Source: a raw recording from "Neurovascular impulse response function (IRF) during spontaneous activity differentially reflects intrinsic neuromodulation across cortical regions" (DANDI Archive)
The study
The authors image the dorsal cortex of awake, head-fixed mice during spontaneous activity and ask whether the coupling between neuronal activity and blood vessels depends on neuromodulation and arousal, and how it differs across cortical regions.

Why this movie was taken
It is one of many runs collected to compare these signals at rest; nobody chose it for its content and it may be uneventful. Male Thy1-jRGECO1a mouse, 111 days old, no stimulus. One hemisphere, front up, midline at left. Panels, left to right, same field, brighter meaning more: neuronal calcium (jRGECO1a dF/F, -4.0 to +4.7%); norepinephrine (GRAB-NE dF/F, -2.6 to +2.1%); total hemoglobin change (blood volume, -2.8 to +3.1 uM); deoxyhemoglobin change (-4.1 to +3.8 uM). 141 frames, 0 to 28 s, about 0.2 s apart (10 Hz, two averaged). Pupil is 0.26-0.32 of eye diameter (run median 0.31) except 0.35-0.38 at about 10-13 s; whisking is 0.04-0.13 (run maximum 1.00). Processed change-from-baseline movies, smoothed; black is outside the brain mask. Single cells are not resolved. Vessel outlines or dimming in panels 1-2 can be artefacts. No motion or bleaching correction was added; scale not recorded; the picture may be rotated or mirrored.

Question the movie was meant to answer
How do calcium, norepinephrine, total hemoglobin and deoxyhemoglobin vary over time and across the cortex during spontaneous activity, and how, if at all, do they relate to one another and to pupil size?

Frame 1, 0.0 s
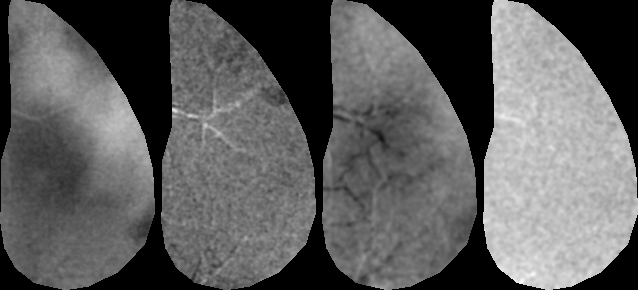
The mouse is in a quiet waking state, with little whisking and a small pupil, and its dorsal cortex is unevenly active over a modestly deoxygenated blood supply. Thy1-driven jRGECO1a reports pooled calcium from excitatory neurons, mostly pyramidal cells and their processes. GRAB-NE reports norepinephrine released by the widely branching axons of locus coeruleus neurons. Active neurons, with astrocytes and interneurons, normally relax arteriolar muscle within a second or two; inflow then raises total hemoglobin and washes out deoxyhemoglobin. In other work norepinephrine can also constrict arterioles, so arousal might reshape this coupling, which is what the experiment probes.

Calcium is now higher in frontal, probably motor, cortex and along a lateral, probably somatosensory, band than in the medial central cortex. Norepinephrine is intermediate and nearly uniform; its bright branching lines follow vessels and probably reflect imperfect hemoglobin correction rather than local release. Total hemoglobin is lowest along branching surface vessels in the central cortex, suggesting that they hold less blood than at baseline. Deoxyhemoglobin is moderately raised almost everywhere, so oxygen delivery is probably low relative to use. One frame cannot show whether the weak medial calcium preceded the low blood volume there.

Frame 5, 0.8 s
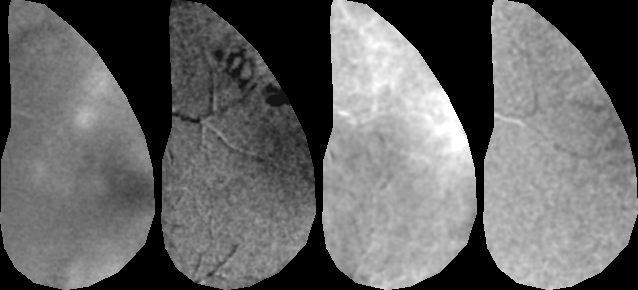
Blood volume is now rising across the hemisphere, most where neurons were active a moment ago. Frontal and lateral calcium faded within about 0.4 s, while total hemoglobin climbed steadily over 0.8 s: by about 3 uM in anterior-lateral cortex and 2.5 uM along the lateral margin, but still nearly 2 uM in medial central cortex, where calcium had been weak. The extra anterior-lateral gain fits arteriolar dilation trailing local activity by under a second, and the shared rise points to wider vascular control, though one episode cannot prove either. Meanwhile excitation is shifting: a posterior, probably visual, patch rose and faded, and a small focus, probably somatosensory, appeared at 0.6 s and persists.

Deoxyhemoglobin eased early by about a third but stayed raised until 0.6 s, and now dips slightly in lateral cortex, so washout has barely begun.

Norepinephrine shows no reliable release: its level flickers globally, and the anterior-lateral dimming accompanies rising hemoglobin, probably through residual light absorption.

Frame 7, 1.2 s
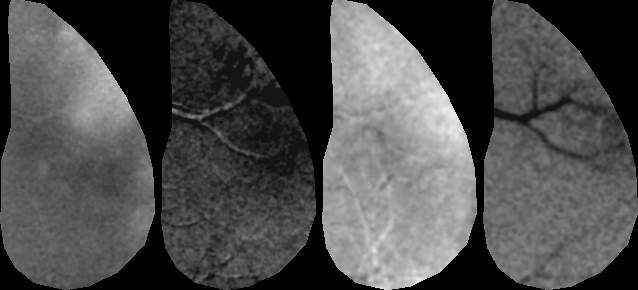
Oxygen-rich blood from the recently active lateral cortex is now probably draining through surface veins. Deoxyhemoglobin dipped first in the lateral branches, while the trunk near the midline was still raised; by 1.0 s the drop had reached the trunk, and by 1.2 s it is deepest there. This lateral-to-medial order fits venous washout: inflow outpaces oxygen use, and less deoxygenated blood is carried toward what is probably the midline sinus. The cortex between the veins falls too, by about 2 uM over the same 0.4 s and less than the trunk, as expected if capillary blood is refreshed along with the veins.

Anterior-lateral blood volume has begun to ease, while branching posterior-medial vessels fill. Excitation has meanwhile broadened from the small focus into an anterior-lateral patch, too recently to explain this washout.

The norepinephrine signal dims further across the cortex even as anterior hemoglobin eases, so my earlier absorption explanation may be incomplete. Its venous trunk turns bright as deoxyhemoglobin falls, showing that vessel signals contaminate it; a true norepinephrine decline remains unproven.

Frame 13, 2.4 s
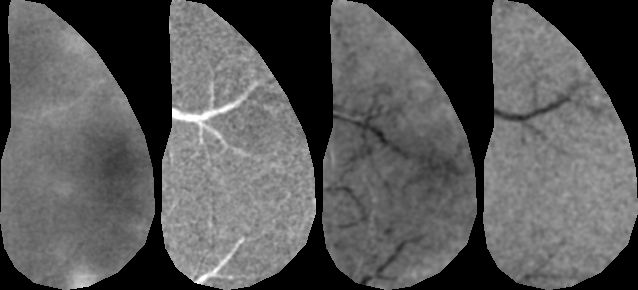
The hyperemia is ending: blood volume in the anterior-lateral cortex eases from 1.2 s and by 2.4 s the whole hemisphere is lower, with the medial venous trunk and a lateral, probably somatosensory, area lowest. Calcium in that lateral area has been low since about 0.4 s, and its hemoglobin falls below the rest of the hemisphere from about 1.6 s. This order fits arteriolar tone returning about a second after local excitation falls, and lower absorption could not explain dimmer calcium. The anterior-lateral burst peaked near 1.4 s and faded without a fresh volume rise, but its cortex stays about 0.7 uM fuller than the hemisphere average to 2.0 s, so a local response probably rides on the wider decline.

Venous deoxyhemoglobin is deepest near 1.4 s, then partly recovers, lateral branches first, as washout wanes. A posterior, probably visual, patch becomes active at 2.2 s, too recently to judge its vascular response.

The norepinephrine signal jumps globally within 0.2 s, dips and rebounds, so its earlier decline was probably flicker; its anterior-lateral dimming clears as hemoglobin falls, restoring the absorption explanation.

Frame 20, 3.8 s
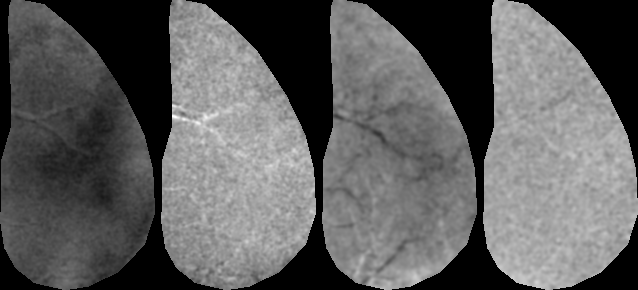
Excitation is falling over much of the hemisphere, probably because excitatory neurons are firing less together. The low-calcium zone spreads from lateral, probably somatosensory, cortex toward the midline and is deepest at 3.8 s. Blood volume stays relatively low laterally within that zone, so excess hemoglobin absorption is unlikely to explain the local calcium dip. A patch at the lateral margin escapes, peaking near 3.6 s, too recently to judge its vascular response.

The posterior, probably visual, patch peaks around 2.6 s and fades. Posterior-medial vessels and the posterior rim then hold more blood from about 3.2 s. These vessels show little deoxyhemoglobin contrast, so they are probably dilating arterioles. The delay fits coupling, though blood volume also recovers frontally, without a matching calcium burst.

Deoxyhemoglobin rises slightly overall and the venous trunk loses most of its dip by 2.8 s, so washout has largely ended. Norepinephrine only flickers.

The rebound by 2.8 s suggests that part of the hemisphere-wide volume loss I called ending hyperemia was brief fluctuation.

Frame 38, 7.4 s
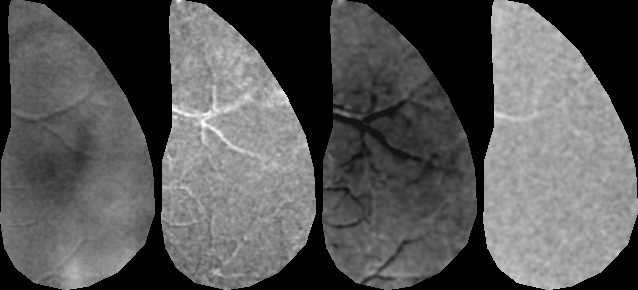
The cortex receives less oxygenated blood for a few seconds, even as its lateral neurons fire in bursts and then draw some blood back locally. Total hemoglobin is lowest at 4.8-5.0 s, deepest in the anterior-lateral and lateral cortex, and anterior-lateral calcium is deepest at about the same time. Deoxyhemoglobin rises to a peak near 5.3 s, and the venous trunk stands out until about 6.4 s. Less blood holding more deoxyhemoglobin means less oxyhemoglobin, probably from arteriolar constriction after the earlier quiet. Deoxyhemoglobin returns to mid-range by 6.8 s.

Lateral, probably somatosensory, neurons are active at 4.2-4.8 s, beyond the 3.6 s peak I noted, and again at 5.6 s. Lateral blood volume recovers by 5.6-5.8 s, while the silent anterior-lateral cortex stays depleted; this delay of about a second fits local coupling. By 7.4 s volume falls across the hemisphere, especially in veins, although calcium has risen broadly from its trough, so local coupling cannot explain this drop.

The norepinephrine signal jumps at 5.0 s and is back by 5.4 s. Constriction by norepinephrine is possible, but the speed, small pupil and inverting vessel contrast favour artefact.

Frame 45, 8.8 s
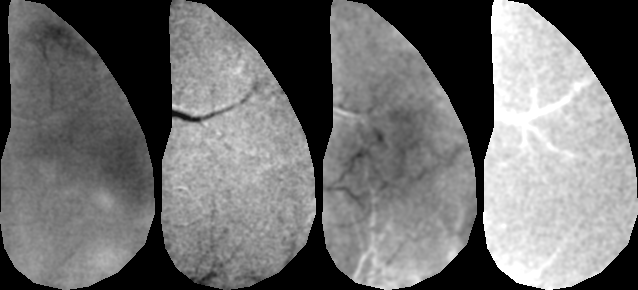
Blood over the hemisphere is losing oxygen, probably because inflow has slowed while neurons keep consuming it. Total hemoglobin is low first, lowest at 7.6 s and especially in the central veins; deoxyhemoglobin then climbs for more than a second, along the venous trunk and its branches and through the cortex between them, and is highest at 8.8 s. Total hemoglobin recovers by 8.8 s, but by roughly as much as deoxyhemoglobin rises, so the refilling need not mean fresh oxygenated blood.

Calcium falls across frontal and medial cortex until 8.0 s. A lateral, probably somatosensory, patch then fires at 8.0-8.4 s, and excitation rebounds broadly at 8.4-8.6 s, sparing an oblique central band, before subsiding. The volume drop preceded the trough, so local quiet cannot have started it. Posterior-medial vessels, probably arterioles, fill from 7.8 s after posterior, probably visual, activity at 7.0-7.4 s, which fits local coupling.

The norepinephrine panel's trunk flips from bright to dark as venous deoxyhemoglobin rises, again indicating contamination; with the pupil still small, no release is evident.

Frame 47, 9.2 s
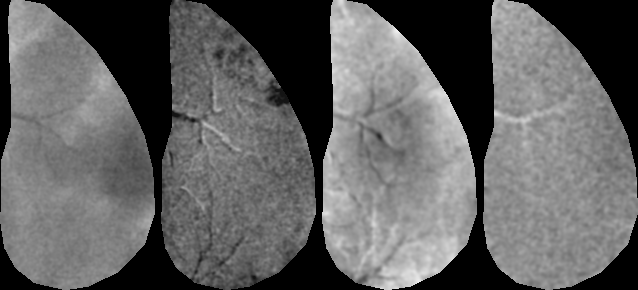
Oxygenated blood is returning to the cortex. Total hemoglobin rises most along the frontal, lateral and posterior margins while deoxyhemoglobin falls everywhere, so oxyhemoglobin must be increasing. The broad calcium rebound at 8.4 s and the lateral burst just before it came early enough to have dilated arterioles: lateral, probably somatosensory, cortex, which fired at 8.2-8.4 s, gains blood now although its own calcium has since dropped, and the central cortex, which partly overlaps the band the rebound spared, stays least filled. This pattern fits a coupling delay of somewhat under a second.

Deoxyhemoglobin clears from the cortex and smaller venous branches first and lingers in the trunk, fitting downstream drainage.

Frontal and anterior-lateral neurons become more active only by 9.2 s, too late to start this inflow.

The norepinephrine signal drops globally by 9.0 s, with dark anterior-lateral patches where blood volume rises, again suggesting absorption rather than changed release.

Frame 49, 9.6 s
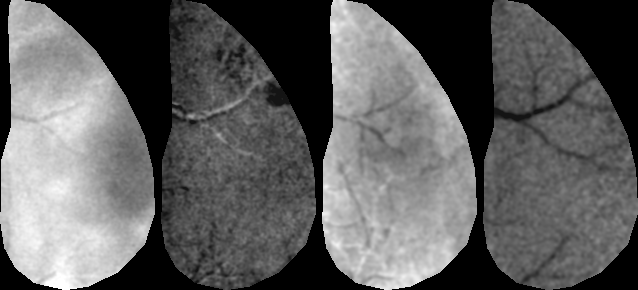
Excitatory neurons across the medial and posterior cortex become active together. A posterior, probably visual, area and a small parietal focus lead at 9.4 s. By 9.6 s high calcium spans the midline territory and reaches frontal cortex, while lateral, probably somatosensory, cortex stays low. Global flicker cannot explain that regional pattern. The pupil record dilates from about 10 s, so this may be the start of an arousal shift, though the norepinephrine signal only jumps and falls back, giving no evidence of release.

Blood volume stays raised and fills slightly in the central cortex, while deoxyhemoglobin falls further, fitting continued inflow of oxygenated blood. That inflow began before this burst, so its vascular response is still to come.

Deoxyhemoglobin drops in the lateral venous branches by 9.4 s while the trunk near the midline is still slightly raised, and by 9.6 s the trunk is deepest. The front of oxygen-rich blood therefore reaches the trunk last, which supports downstream drainage toward the midline, though the 0.2 s step is quick.

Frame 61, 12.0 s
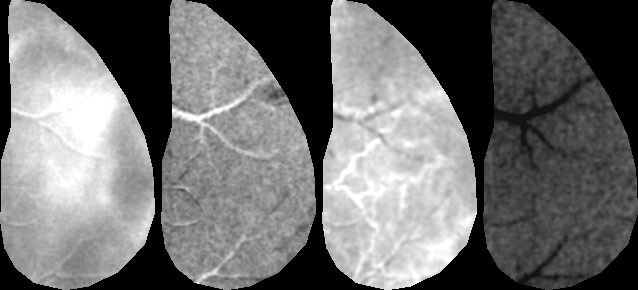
Arterioles over the medial and posterior cortex dilate about a second after the neurons beneath them burst together. Medial calcium crests at 9.8 s, leaving the small parietal focus standing out to 10.4 s. Blood volume dips to 10.2 s; then a branching tree fills from 10.4 s, strongly by 10.8 s, and is still full at 12.0 s. Its low deoxyhemoglobin contrast identifies it as probably arterial. Frontal cortex gains far less blood, which fits regional coupling. However, the pupil dilates over the same period, so arousal could drive both signals.

Excitation then builds again from central-lateral cortex at 11.6 s into a hemisphere-wide burst at 11.8 s, the largest so far, and is retreating toward central and anterior-lateral cortex by 12.0 s. Its vascular response is still to come.

Deoxyhemoglobin stays 2-3 uM below baseline, most in the veins and lowest near 11.4 s, before that second crest, so inflow outpaces oxygen use.

The norepinephrine signal rises at 10.0-10.4 s, near pupil dilation, but collapses by 10.8 s, and filling arterioles print dark into it. Release is possible but unproven.

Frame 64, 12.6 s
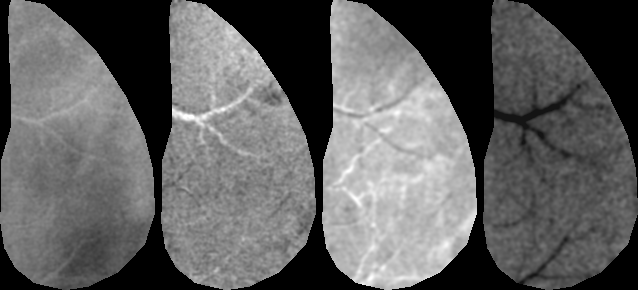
The broad burst that crested at 11.8 s ends abruptly, even though the pupil is still dilated, so sustained arousal is not holding these neurons active. Most of the calcium is lost by 12.2 s. An anterior-lateral remnant fades through 12.4 s, and by 12.6 s posterior, probably visual, cortex is lowest. The fall runs over several frames and removes the regional contrast, with the lateral margin no longer a trough, so it is a real end to the excitation.

Blood volume shifts sideways. Medial cortex eases, while anterior-lateral and lateral, probably somatosensory, cortex stay near their own highest filling through 12.4-12.6 s, about 0.6 s after the burst reached them. This fits a local response to the second burst. The posterior-medial arterioles remain well filled to 12.4 s and start losing contrast at 12.6 s.

Deoxyhemoglobin edges up in the cortex between vessels while the venous trunk and branches stay low. This fits draining veins still carrying oxygen-rich blood as inflow wanes.

The norepinephrine signal drops globally and rebounds by 12.6 s, giving no reliable sign of release.

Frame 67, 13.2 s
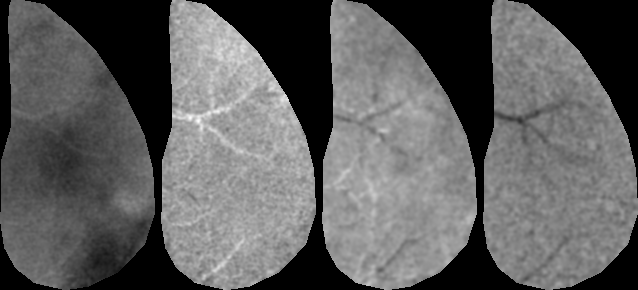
The hyperemia that followed the two bursts is ending, and the cortex is losing oxygenated blood: total hemoglobin falls while deoxyhemoglobin rises, so oxyhemoglobin must be dropping. The posterior-medial arterioles fade further but remain faintly filled, and the veins now hold less blood than the surrounding cortex. Anterior-lateral cortex stays slightly fuller than average to 13.2 s, as expected if its later burst kept its arterioles open a little longer. Venous deoxyhemoglobin recovers over successive frames, the finer branches losing contrast before the trunk, which supports the drainage explanation.

Excitatory neurons quieten too. Calcium sinks into a medial-central trough, and posterior, probably visual, cortex stays low. A small posterior-lateral patch grows clear by 13.2 s, too late to judge its vascular effect.

The norepinephrine signal brightens broadly by 13.2 s, just as the pupil's dilation ends and hemoglobin falls. Reduced absorption explains this better than release.

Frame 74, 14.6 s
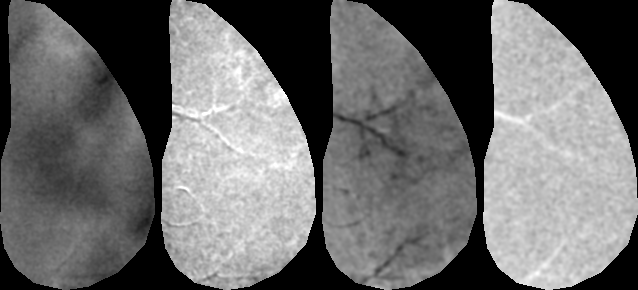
The cortex swings from oxygen-rich inflow into an undershoot: total hemoglobin keeps falling to 14.6 s while deoxyhemoglobin rises, so oxyhemoglobin must be dropping. The posterior-medial arterioles stay filled through 13.6 s but lose most of their contrast by 14.2 s, probably as tone returns after the medial burst. The venous trunk loses its deoxyhemoglobin dip by about 13.6 s, then becomes raised by 14.6 s, fitting less oxygenated blood draining as inflow slows.

Excitation is patchy. The posterior-lateral patch strengthens to 13.6 s, shifts forward and medially by 14.2 s, then fades. It has no clear hyperemia yet, although the wider volume loss could hide one. A persistent medial-central trough remains. The sharp dark arc in frontal cortex, clearest at 14.0 s, has the same fixed outline as in the earlier deoxyhemoglobin rises, so it may owe more to absorption or optics than to quiet neurons.

The norepinephrine signal is high from 14.2 s, but the small pupil and falling hemoglobin favour reduced absorption over release. Paired light and dark vessel edges also suggest slight brain motion.

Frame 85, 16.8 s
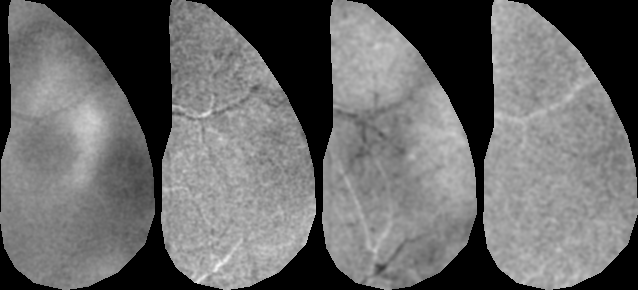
Blood is returning to the cortex where neurons have just been active. Excitation rises along the lateral, probably somatosensory, margin at 15.0 s, concentrates farther back by 15.6 s, and appears in two lateral patches and frontal cortex at 16.0 s. Lateral and frontal cortex become fuller than the rest by 15.4 s, before the hemisphere as a whole begins to recover; volume is highest at 16.8 s, while the medial-central calcium trough remains poorly filled. This overlap and a delay of up to about a second fit local arteriolar dilation. The posterior-medial arterioles also fill by 16.8 s without a clear preceding posterior burst, so wider vascular control probably contributes.

Deoxyhemoglobin stays on its plateau until about 15.2 s, then falls steadily and the venous trunk loses contrast while total hemoglobin is still low, so oxygenated blood is replacing deoxygenated blood before the volume rises.

After a lull at 16.4 s, a central-lateral band of neurons becomes active with frontal cortex by 16.8 s, too late to have caused this filling. The norepinephrine signal flickers and ends dim frontally where hemoglobin rises, favouring absorption over changed release.

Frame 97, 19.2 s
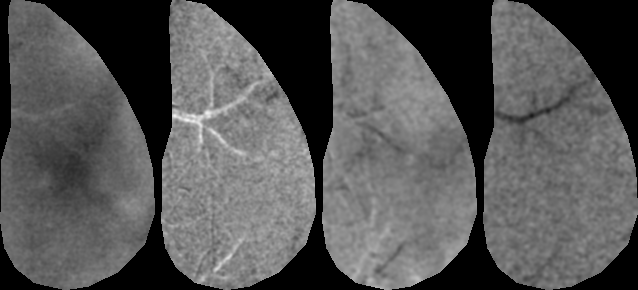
Oxygenated blood reaches the veins after the 15-16 s activity, and a second, smaller wave follows. Total hemoglobin peaks at 17.2-17.4 s, in frontal cortex and the posterior-medial arterioles, and is easing by 17.6 s. Venous deoxyhemoglobin falls step by step from 16.8 s and is deepest near 17.6 s. It partly recovers by 18.2-18.4 s, side branches more than the trunk, then deepens again to 19.0-19.2 s.

Excitatory neurons in anterior-lateral cortex fire in repeated bursts from 17.6 to 18.4 s; activity reaches the margin at 18.8 s, with a brief medial parietal focus. Blood volume there is relatively high from 18.0 s through 19.2 s, and the renewed venous washout follows, so this inflow fits local coupling. A lateral patch partly overlapping the 16.8-18.4 s calcium trough is emptier by 19.2 s, which also fits. By then calcium is low broadly, deepest centrally.

The norepinephrine collapse at 17.2 s, with paired vessel edges, reverses within 0.4 s, and its veins brighten as deoxyhemoglobin falls, so no release is evident.

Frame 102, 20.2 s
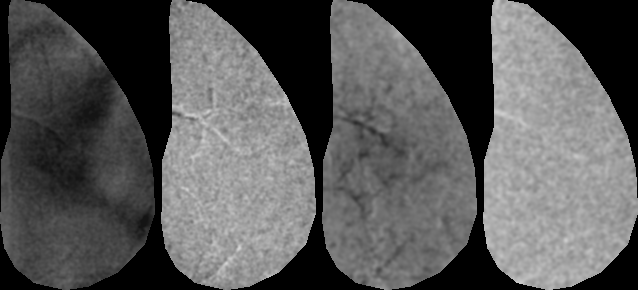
Oxygenated inflow gives way to an undershoot as excitatory neurons quieten. Total hemoglobin falls to 19.8 s, most in the veins and central cortex, while deoxyhemoglobin rises steadily to 20.0 s, so oxyhemoglobin must be dropping. The posterior-medial arterioles lose their filled contrast, and some vessels there are depleted by 20.2 s, probably because arteriolar tone is returning. The venous trunk loses its deoxyhemoglobin dip by 19.8 s; its midline end and an oblique branch are slightly raised by 20.0 s, fitting oxygen-poorer drainage.

Calcium's central trough was already present at 19.0-19.2 s, just before the central cortex lost most of its blood, so local quiet probably contributed there. From 19.8 s the trough extends into a band reaching the anterior-lateral and posterior-lateral cortex, deepest at 20.2 s; that wider quieting comes after the volume loss and its own vascular effect is still to come. A lateral, probably somatosensory, patch fades but stays above it. Rising deoxyhemoglobin might dim calcium generally, but is too uniform to create this band.

The norepinephrine signal jumps to 19.6 s, collapses at 19.8 s and rebounds, giving no reliable sign of release.

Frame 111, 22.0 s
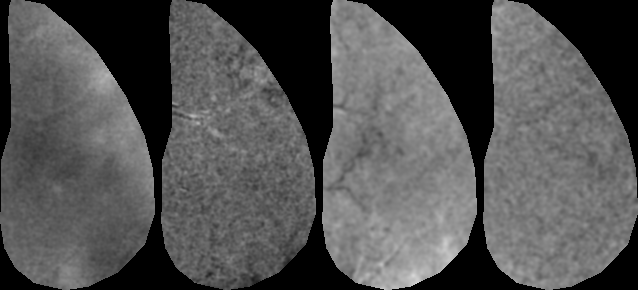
The cortex moves from quiet, oxygen-poor undershoot into renewed activity and refilling. Calcium stays low to 20.8 s, and blood volume is lowest at 21.0 s, most in the veins and central and anterior-lateral cortex, as expected if the wider quieting let arterioles constrict. Excitatory neurons become active in central patches from 21.0 s and at the posterior-lateral rim by 21.2 s. Activity shifts to anterior-lateral cortex by 21.4-21.6 s and its margin by 22.0 s, leaving a medial-central trough.

Blood volume begins recovering at the posterior-lateral rim by 21.2 s, too close to the local calcium rise to show which led. Its later posterior spread fits dilation, while medial-central cortex fills less.

Venous deoxyhemoglobin builds to 21.4-21.6 s, so early refilling need not be oxygen-rich. Deoxyhemoglobin then drops over successive frames to 22.0 s, indicating more oxyhemoglobin, although paired vessel edges at 21.4-21.8 s show that motion blurs the trunk's contrast. The norepinephrine signal collapses at 21.4 s while the pupil stays small, giving no reliable evidence of changed release.

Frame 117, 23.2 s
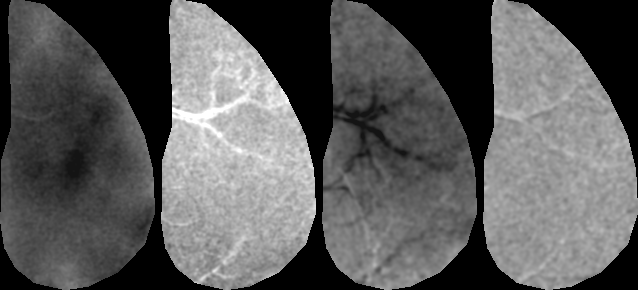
Blood drains from the hemisphere despite recent lateral excitation, so local neurovascular coupling cannot explain the main vascular change. The anterior-lateral neurons peak at 22.4 s and quieten, and the more posterior lateral band persists to about 23.0 s; the central calcium trough is deepest at 23.2 s. Yet total hemoglobin falls from 22.0 s, most in the central venous tree, and lateral cortex is depleted by 22.8 s, when coupling would predict filling. Wider arteriolar constriction or increased venous outflow probably overrides the local response. Only fine posterior-medial vessels, probably arterioles, gain contrast from 22.8 s.

Venous deoxyhemoglobin is low at 22.2-22.6 s, then the trunk loses its dip and is raised by 23.2 s as the cortex rises too. With less total hemoglobin, oxyhemoglobin must be falling. The refilling at 22.0 s was therefore brief.

The norepinephrine signal climbs unevenly, with bright veins, as hemoglobin falls; with the pupil small, reduced absorption is likelier than release.

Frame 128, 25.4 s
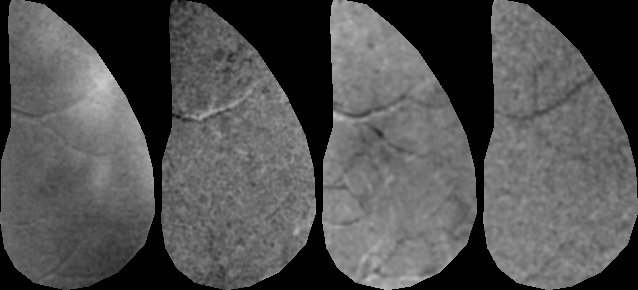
Oxygenated blood returns to the cortex after the undershoot deepens further. Deoxyhemoglobin climbs to about 24.0 s, most in the venous trunk, while blood volume stays low. Deoxyhemoglobin then falls, total hemoglobin recovers broadly by 25.0-25.4 s, and the branches and then the trunk turn low, so oxyhemoglobin must be rising and reaching the veins. The trunk's abrupt volume drop at 24.6 s, with paired vessel edges in neighbouring frames, probably includes brain motion.

Excitatory neurons fire along the lateral and frontal margins at 24.0 s, then in medial-central patches at 24.6-24.8 s. The lateral activity comes about a second before refilling, as arteriolar dilation would predict, and medial-central cortex, emptiest at 24.6 s, catches up only by 25.4 s, nearly a second after its own activity. The filling is still broader than either patch, so recovery from wider constriction probably contributes. The strong anterior-lateral burst at 25.4 s is too late to have started it.

The norepinephrine signal flickers until 25.0 s, then drops, most in frontal cortex, as hemoglobin rises. With the pupil small, absorption remains likelier than changed release.

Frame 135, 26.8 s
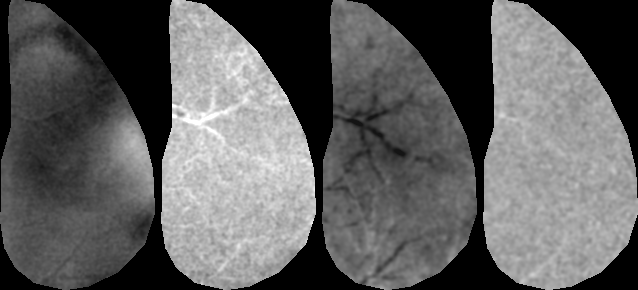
Excitation sweeps backward along the lateral cortex while the blood supply contracts, so local coupling does not explain the main vascular change. The anterior-lateral burst persists to 25.6 s, activity shifts to a posterior-lateral focus by 25.8 s, then fades. A quiet zone spreads through anterior-lateral and central cortex, while a lateral, probably somatosensory, patch strengthens by 26.8 s, too late to judge its effect.

Blood volume drops everywhere by about 1.3 uM at 25.8 s. The step is faster than arteriolar tone usually changes, but the loss persists beyond 26.6 s, so it is not momentary flicker, and the veins keep losing hemoglobin. The lateral margin, recently active, loses least by 26.2-26.4 s, and medial-central cortex stays emptier, so a weak local response may survive under the wider loss. Venous deoxyhemoglobin is lowest around 25.6-25.8 s; its dip is gone by 26.4 s as the cortex rises, so oxyhemoglobin must be falling, probably through wider constriction. The return of oxygenated blood at 25.4 s was therefore short-lived.

The norepinephrine signal climbs to 26.8 s, but its veins stay bright after the deoxyhemoglobin dip ends, matching their low total hemoglobin. With the pupil small, absorption remains likelier than release.

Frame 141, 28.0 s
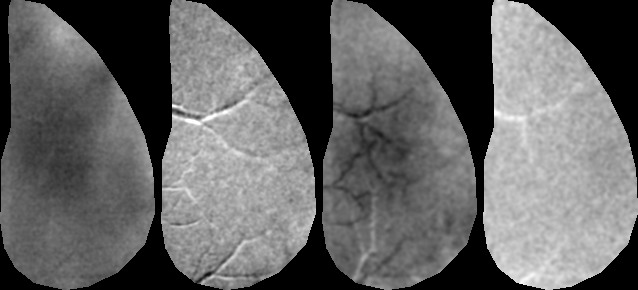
The cortex refills without gaining oxygen. The veins are emptiest at 27.0 s, then total hemoglobin recovers, most along the lateral margin and frontally, while the central cortex stays poor. Deoxyhemoglobin climbs in the veins and between them together to about 27.4 s and then holds high, so oxyhemoglobin barely changes; slow inflow with continuing oxygen use probably still dominates.

The lateral, probably somatosensory, neurons quieten unevenly after 26.8 s; the lateral filling from 27.4 s follows at a plausible coupling delay, and the poorly filled centre overlaps the calcium trough. Posterior-medial vessels, probably arterioles, fill without a matching burst. An anterior-lateral focus strengthens from 27.6 s, too late to judge its effect.

The norepinephrine signal drops and rebounds twice, with paired vessel edges suggesting motion, so no release is evident. Across the run, regional differences in blood volume follow regional differences in activity by about a second, beneath hemisphere-wide vascular swings; one pupil dilation cannot establish what arousal contributes.

